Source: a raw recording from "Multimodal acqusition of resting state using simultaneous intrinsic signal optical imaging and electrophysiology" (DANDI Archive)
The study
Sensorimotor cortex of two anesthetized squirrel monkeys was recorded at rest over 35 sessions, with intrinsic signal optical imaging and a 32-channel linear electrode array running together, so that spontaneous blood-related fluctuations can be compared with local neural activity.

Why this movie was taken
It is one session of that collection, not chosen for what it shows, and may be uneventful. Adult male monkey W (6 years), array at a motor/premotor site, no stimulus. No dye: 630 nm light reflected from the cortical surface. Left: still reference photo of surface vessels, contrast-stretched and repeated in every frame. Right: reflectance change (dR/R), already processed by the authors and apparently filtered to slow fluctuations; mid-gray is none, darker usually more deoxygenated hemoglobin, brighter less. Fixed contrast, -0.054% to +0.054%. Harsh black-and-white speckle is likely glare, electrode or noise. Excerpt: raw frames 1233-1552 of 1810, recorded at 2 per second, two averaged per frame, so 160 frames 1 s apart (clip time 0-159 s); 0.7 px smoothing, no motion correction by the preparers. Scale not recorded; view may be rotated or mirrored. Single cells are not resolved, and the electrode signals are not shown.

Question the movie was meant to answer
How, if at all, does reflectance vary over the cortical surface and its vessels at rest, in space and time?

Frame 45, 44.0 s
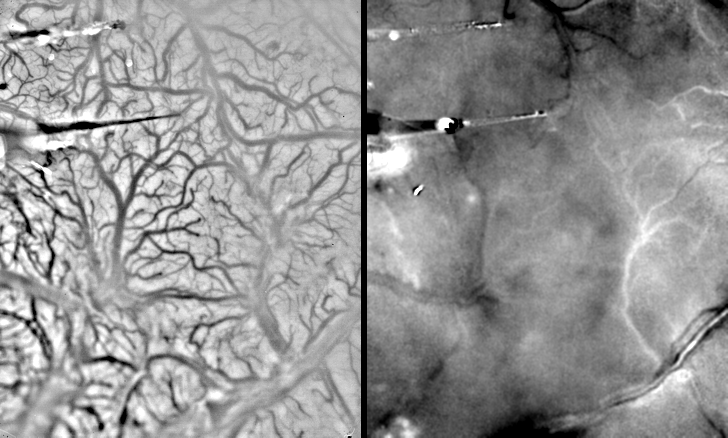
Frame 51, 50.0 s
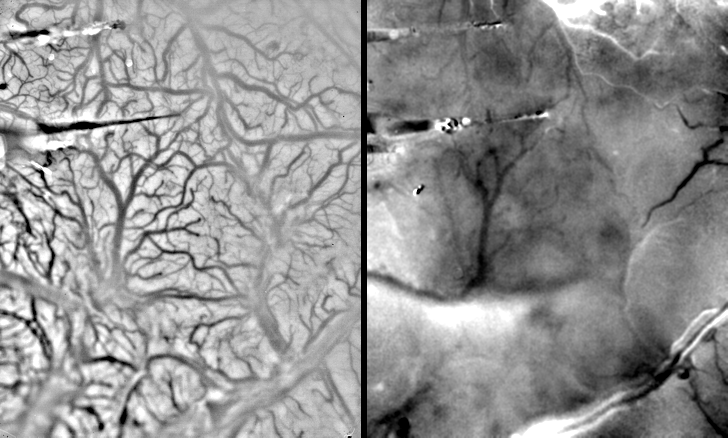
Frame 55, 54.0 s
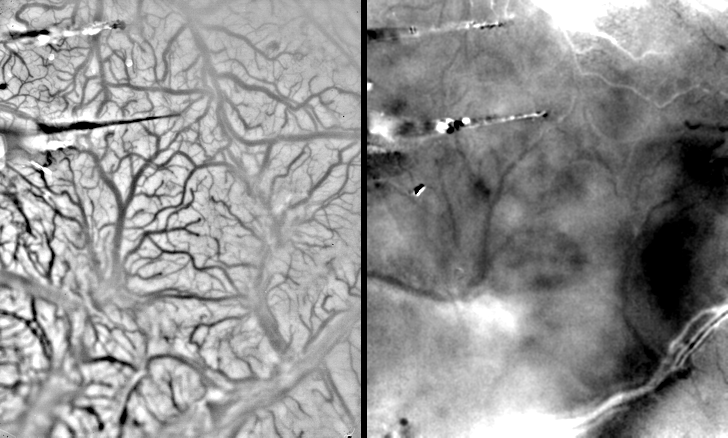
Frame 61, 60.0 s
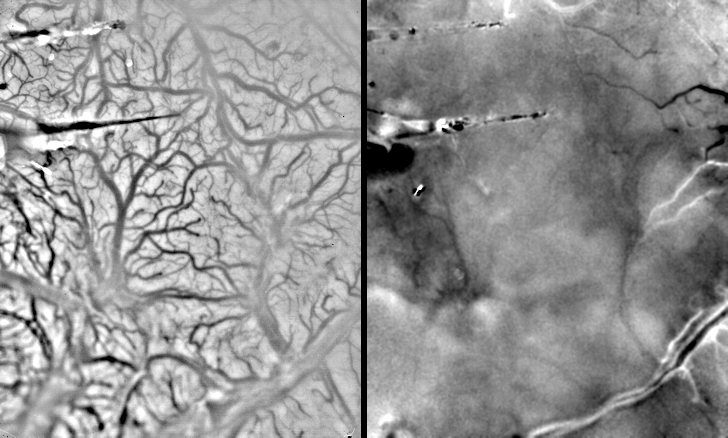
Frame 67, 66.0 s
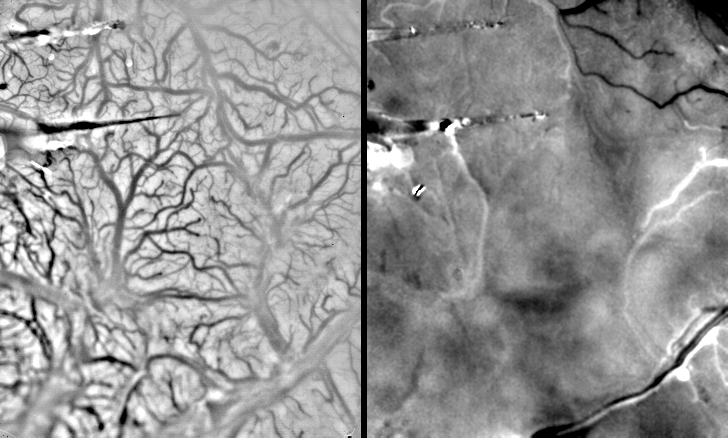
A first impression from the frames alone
The top vein and the branching vein may be joined by a bridging vessel rather than being separate trees. The notes treat the top vein and the branching vein as different territories. At 44-45 s bright fine branches and a diagonal line converge on the branching vein's junction from above. At 49-50 s a bright line runs from the top vein's thick end down toward that junction. At 63-68 s a dark band follows much of the same path, and at 113-118 s a bright line again reaches the junction. The reference photo shows a wide pale vessel on about this course. Pial veins are known to anastomose, so this could be a bridge between two outlets with a watershed that can shift. An artery crossing the venous junction is the main alternative. If the bridge is real, phase differences between the two trees cannot be read as independent drainage.

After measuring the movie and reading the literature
A surface vein may link two drainage trees
A pale diagonal vessel on one monkey's brain, visible in four of four recordings, behaves like a vein connecting two drainage trees in one recording clearly and in others only partly, and its flow direction could not be determined.

The test this idea most needs, dye or flow imaging, cannot be run here, and the best substitute was clear in only one of four recordings.

The cortical surface drains through veins whose reflectance fluctuates slowly. The first reader proposed that a diagonal vessel bridges the top vein and the branching vein on the right.

The vessel itself is seen. It follows a pale course in the reference photo and appears in all three other recordings opened from this animal. Most quoted moments hold: the lower part is bright at 44 s, most of the vessel is dark at 63-68 s, and it is bright throughout at 113-118 s while the right tributary is dark. The 50 s bright line is a neighbouring edge or stream; the traced core is dark. Over the whole movie, the lower pieces are coupled (r 0.74), but the upper and lower halves are not (r 0.01).

Does it join the right tree? Merging veins carry blood side by side, so the diagonal's signal should continue along one wall of the outflow. In 867 it does: r 0.75-0.84 on the left wall, negative on the right, beyond 77 unrelated vessel points and on unfiltered data. In this movie the upper and middle pieces do so marginally and the lower piece does not. In 878 the effect disappears on unfiltered data, and 877 shows none. A venous join is therefore likely, not proven, and a crossing artery remains possible.

Does it join the top tree? In 867 the two halves behave as one vessel (r 0.94; displaced-path limit 0.37). In 877 they only reach the limit, in 878 they fall below it, and here they are uncoupled. The likeliest anatomy is an anastomosis at a small node near (227,142); two separate roots sharing tissue is the main alternative.

Direction is unresolved. Lags on the diagonal conflict between sessions, and even the control veins misbehave in places. A watershed at the node is inference; a moving one is untested.

Excerpts of 160 s, one-second frames and the authors' slow filtering make chance correlations easy, so the weaker results could come from processing. The vessel's course could not. The first reader's caution about phase is reasonable but conditional on the bridge being real.

No paper on the dataset was found, and the record does not mention this. Venous anastomoses on the cortical surface are established (PMC7332106). What remains is one candidate instance in one monkey. Dye or speckle imaging of the node at higher frame rate would settle it.

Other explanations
1. Artery crossing the junction (about 15-20%): argued against by the left-wall stream in 867, with weaker support in main and 878. Not excluded, especially in 877. An artery beside the upper part is also possible.

2. Two root veins meeting at the node without a shared lumen, driven by common tissue or a side branch (about 30%): fits low U-B coupling in 3 of 4 sessions and B-L -0.45 in 878; fits poorly with U-L 0.94 in 867.

3. Lateral motion or high-pass side lobes making paired light/dark edges: a translation template explains a median 0.5-1.8% of spatial variance, but one motion trace correlated -0.85 with the right wall in 867. The 867 left-wall result survives the motion covariate and unfiltered data. The 878 result does not survive unfiltered data, so filtering may have made it.

4. Shared global or filtered signal: unlikely as sole cause; displaced-path medians are -0.14 to 0.11. Wide limits (up to 0.81) show that slow signals correlate easily by chance.

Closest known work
Nearest: PMC7332106 (passages opened) states that there are many anastomoses among arteries and veins of human cortical vessels, citing earlier anatomy, and that arteries cross over veins. Same: pial venous anastomosis is ordinary. Different: human model, no resting signal. What is left as new: only a candidate instance in one squirrel monkey, suggested from label-free resting signals.

PMC4332216 (passages opened): neonatal mouse pial veins form an interconnected plexus that is pruned. Differs in species, age and method.

PMC10622145 (passages opened): macaque motor/premotor intrinsic imaging in which major vessels darken apart from tissue. No drainage topology in the passages read.

PMC11931294 (passages opened): response timing in draining and cortical veins of awake mice. No anastomosis in the passages read.

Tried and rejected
A check's vessel plots omitted the crop offset and are unused. Automatic ridge snapping jumped between parallel streams; replaced by a smooth path. In a check the main movie's lower-diagonal seed points did not agree with each other (r -0.21 and -0.07), so its main-movie profile is weak evidence; a check was run to replace it.

Direction: pairwise lags gave upward transport in U in 4 of 4 sessions and downward in B-L in 3 of 4, reversed in 867. Block bootstrap does not uphold a common direction. L leads the outflow left wall by 0.8 s in 3 of 4 sessions (90% intervals above or at zero in 867 and 877, including it in 878) but -0.5 s in main; the left wall was chosen by correlation with L, so this is not independent. U is opposite in 877 (at the -3 s search limit). Controls were also imperfect: upper-to-lower right tributary is inward in 4 of 4 (0.2-0.6 s), but tributary to outflow is -0.8 s in 878, and the top-right branch has the wrong sign in main.

Reference registration was good for 867 (r 0.92), modest for 878 (0.35) and 877 (0.38). In the top vein the upper diagonal has its own peak at y 78 but peaks overlap higher up.

Excerpting and averaging: only 160 s per session, 1 s frames and authors' filtering were available. These limit lag resolution and inflate chance correlation; they cannot create the vessel course seen in the photo, but could produce the weaker correlations.

